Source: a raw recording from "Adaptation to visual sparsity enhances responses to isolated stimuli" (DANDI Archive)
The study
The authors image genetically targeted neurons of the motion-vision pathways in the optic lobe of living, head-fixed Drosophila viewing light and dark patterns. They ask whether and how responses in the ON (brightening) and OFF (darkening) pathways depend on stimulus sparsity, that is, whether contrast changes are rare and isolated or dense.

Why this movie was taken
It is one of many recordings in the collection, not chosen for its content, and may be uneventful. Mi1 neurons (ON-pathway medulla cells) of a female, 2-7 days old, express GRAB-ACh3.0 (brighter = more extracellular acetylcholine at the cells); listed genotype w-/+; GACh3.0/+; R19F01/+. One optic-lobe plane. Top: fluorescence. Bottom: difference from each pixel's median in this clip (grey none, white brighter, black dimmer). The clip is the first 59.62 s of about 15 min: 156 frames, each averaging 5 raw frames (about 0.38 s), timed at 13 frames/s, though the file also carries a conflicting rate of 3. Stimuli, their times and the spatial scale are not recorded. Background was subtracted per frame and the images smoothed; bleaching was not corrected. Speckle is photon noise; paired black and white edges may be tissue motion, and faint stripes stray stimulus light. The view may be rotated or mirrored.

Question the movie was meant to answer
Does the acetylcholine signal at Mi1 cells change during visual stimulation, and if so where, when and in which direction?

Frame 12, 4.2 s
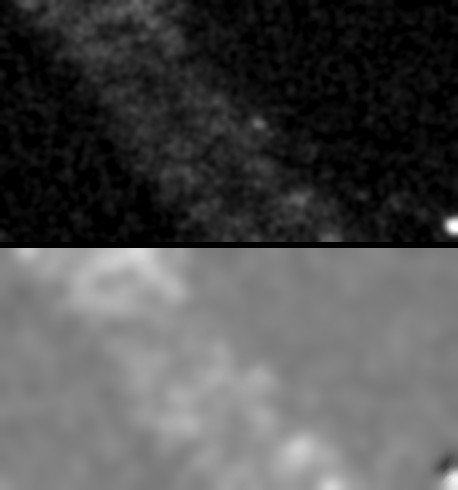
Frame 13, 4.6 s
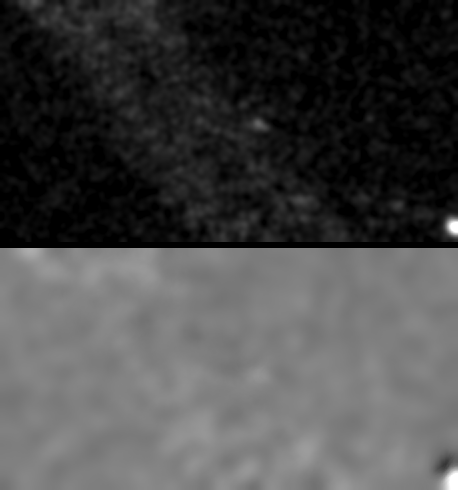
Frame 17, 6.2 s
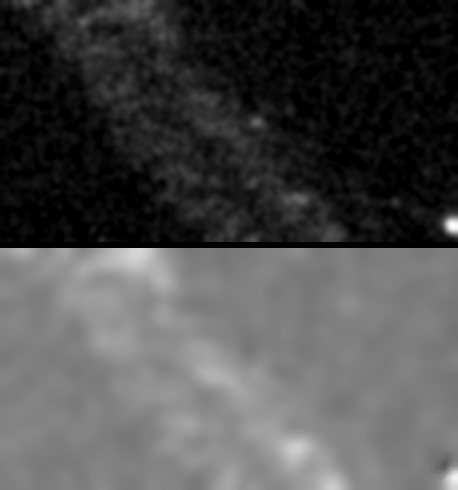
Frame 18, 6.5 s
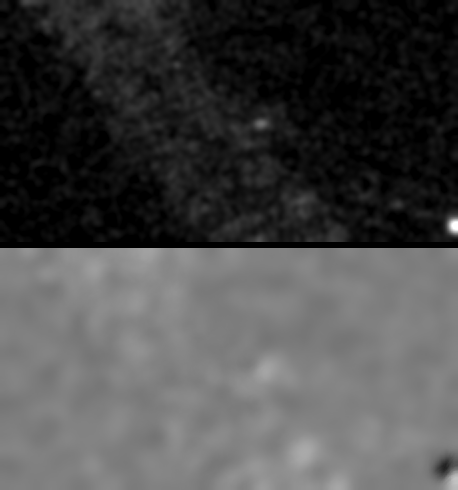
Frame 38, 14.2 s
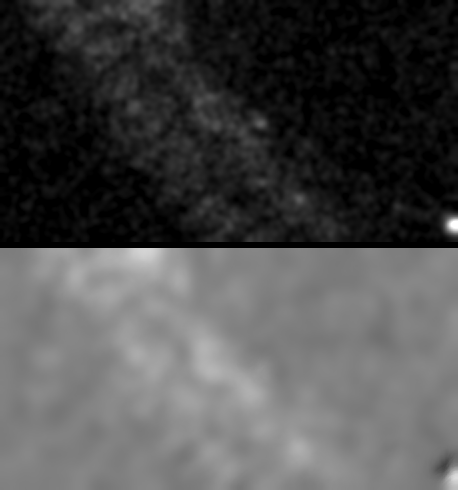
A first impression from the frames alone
Local acetylcholine rises may be larger during a travelling wave than during a band-wide pulse. Seen: synchronous pulses raise the band about 30-65% above median, while waves at 27.7, 45.4 and about 56.5 s bring local stretches to about twice median. Inference: if pulses are wide-field flashes and waves are edges, release per column may be stronger when few columns are active together, through weaker lateral inhibition or less adaptation. This bears directly on the study's sparsity question. Caveats: band averages are being compared with local peaks, contrast is unknown, and brief pulses can be clipped by the 0.38 s averaging.

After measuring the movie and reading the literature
Sweeping light versus flashes: difference not established here
In this fly the acetylcholine signal was not reliably higher when activity swept across the visual tissue than when the whole area lit up at once; two of five flies did show a clear difference, but the unrecorded stimuli prevent any statement about its cause.

Mi1 cells are columnar neurons of the fly's ON pathway; the sensor reports acetylcholine reaching them. The proposal was that a column sees more acetylcholine during a travelling wave than during a band-wide pulse, through weaker lateral inhibition or less adaptation. The tests that would decide this, a stimulus log, matched contrast and area, raw-rate data and receptor block, could not be run. The test that could be run came out against a firm effect in this movie.

Seen: seven pulses about 2 s apart, then four waves, two in each direction. All five other movies show the same order at nearly the same frames, and one strand of the glutamate-sensor movie dims at those times. A shared visual stimulus is the natural inference; flashes followed by moving light edges or bars is a guess.

The quoted amplitudes are right but compare band averages (28-61%) with local maxima at the lower-right end (95-125%). In the same segments, with one rule, matched windows and the noise floor removed, the wave-to-pulse peak ratio is 1.28: waves win 20 of 28 pairs, 2 of 4 waves beat the best pulse, p=0.32. Adding the neighbouring frame, which tolerates frame timing, gives 1.22 and p=0.41. The four-frame integral is 0.80-1.13. Ten of ten segments lean towards waves in peak, but they share four events.

Across acetylcholine flies the mean ratio exceeds 1 in 5 of 5, and is clear in 2 of 5, where 3-4 of 4 waves beat the best pulse and the phase-tolerant ratio is 1.62 and 1.86. In the other two, 0 of 4 waves beat the best pulse in peak, and in one only 4 of 10 segments favour waves. The glutamate movie gives 1.00.

Could processing produce it? Averaging five raw frames can clip pulses caught between frames, and displaying band means against local peaks inflates the gap; together these can account for most of it here. They do not explain the two clear flies. The one-minute excerpt also fixes the order, with pulses early, close together and on a decaying baseline, and waves late and spaced by 7-11 s.

The cause is untested. Adaptation is seen in one fly's train and absent here. Glutamate dimming ramps before waves, hinting at a different local light history, but its half-height width is not longer.

The nearest paper opened, PMC13211874, shows that C2 lowers Mi1 calcium responses to full-field light, without changing Mi1's spatial receptive field. What is left as new is an uncontrolled wave excess in 2 of 5 flies. The record's abstract does not report it; the full paper was not available.

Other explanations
Tests needed for a cause and not possible here: stimulus log; matched contrast and interval with varied area; raw frame rate; receptor block. None could be run.
1. Lateral (surround) inhibition weakens wide-field responses, about 15%. For: clear wave excess in 2 of 5 flies; published full-field suppression in this pathway. Against: not clear in 3 of 5; no excess in the glutamate movie (1.00); area never varied alone.
2. Adaptation to the 2 s pulse train, about 15%. For: rec_16123699 falls from 0.35 to 0.10 over the train. Against: the main movie does not fall (0.25 to 0.41), and rec_16123673 and rec_16123891 tend to rise, yet these two show the largest wave excess.
3. Different local light step in waves (part of the best explanation). For: mean glutamate dimming before a wave ramps over several frames and ends abruptly. Against: one fly; half-height widths there were not longer for waves (1.66-1.84 versus 2.00 frames); stimulus unknown.
4. Motion or focus, under 5%. Against: same timing in all flies, after registration, opposite sign with the glutamate sensor. Three GRAB movies had alignment jumps (12, 8 and 3) that add error.

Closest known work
Nearest opened: PMC13211874. Silencing GABAergic C2 raises Mi1 calcium peaks to full-field light; T4 hardly responds to full-field flashes unless C2 or C3 is blocked. Same: inhibition of full-field ON responses in the Mi1 pathway. Differs: calcium, not acetylcholine at Mi1; no matched flash-versus-edge amplitude in the passages read; C2 silencing left Mi1 receptive-field spatial structure unchanged, which speaks against C2 as a spatial surround for Mi1. Left as new: only an uncontrolled wave excess of the transmitter signal in 2 of 5 flies.
PMC11450186 (passages): wide-field divisive luminance normalisation in Tm1 and Tm9. Differs: OFF-pathway cells, background luminance.
PMC8967382 (passages): L1 calcium to moving ON edges and full-field steps; amplitudes not compared in passages read.
PMC9512824 (abstract only): retinal bipolar release favours emerging objects over continuous motion. Differs: vertebrate retina.

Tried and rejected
First mask covered only the upper-left band, replaced. The 1.71 ratio and p=0.006 used unequal baselines; not relied on. My earlier post-hoc exclusion of weak segments in three movies raised ratios (1.95, 1.98, 1.51); with all segments and matched windows they are 1.66, 1.68, 1.12. The earlier glutamate ratio of 1.8 became 1.1-1.5, then 1.00; the other strand shows no clear events. 'All five flies' as a firm effect is withdrawn. Folding at 5.2 frames showed the pulse shape but cannot recover single raw-rate peaks.

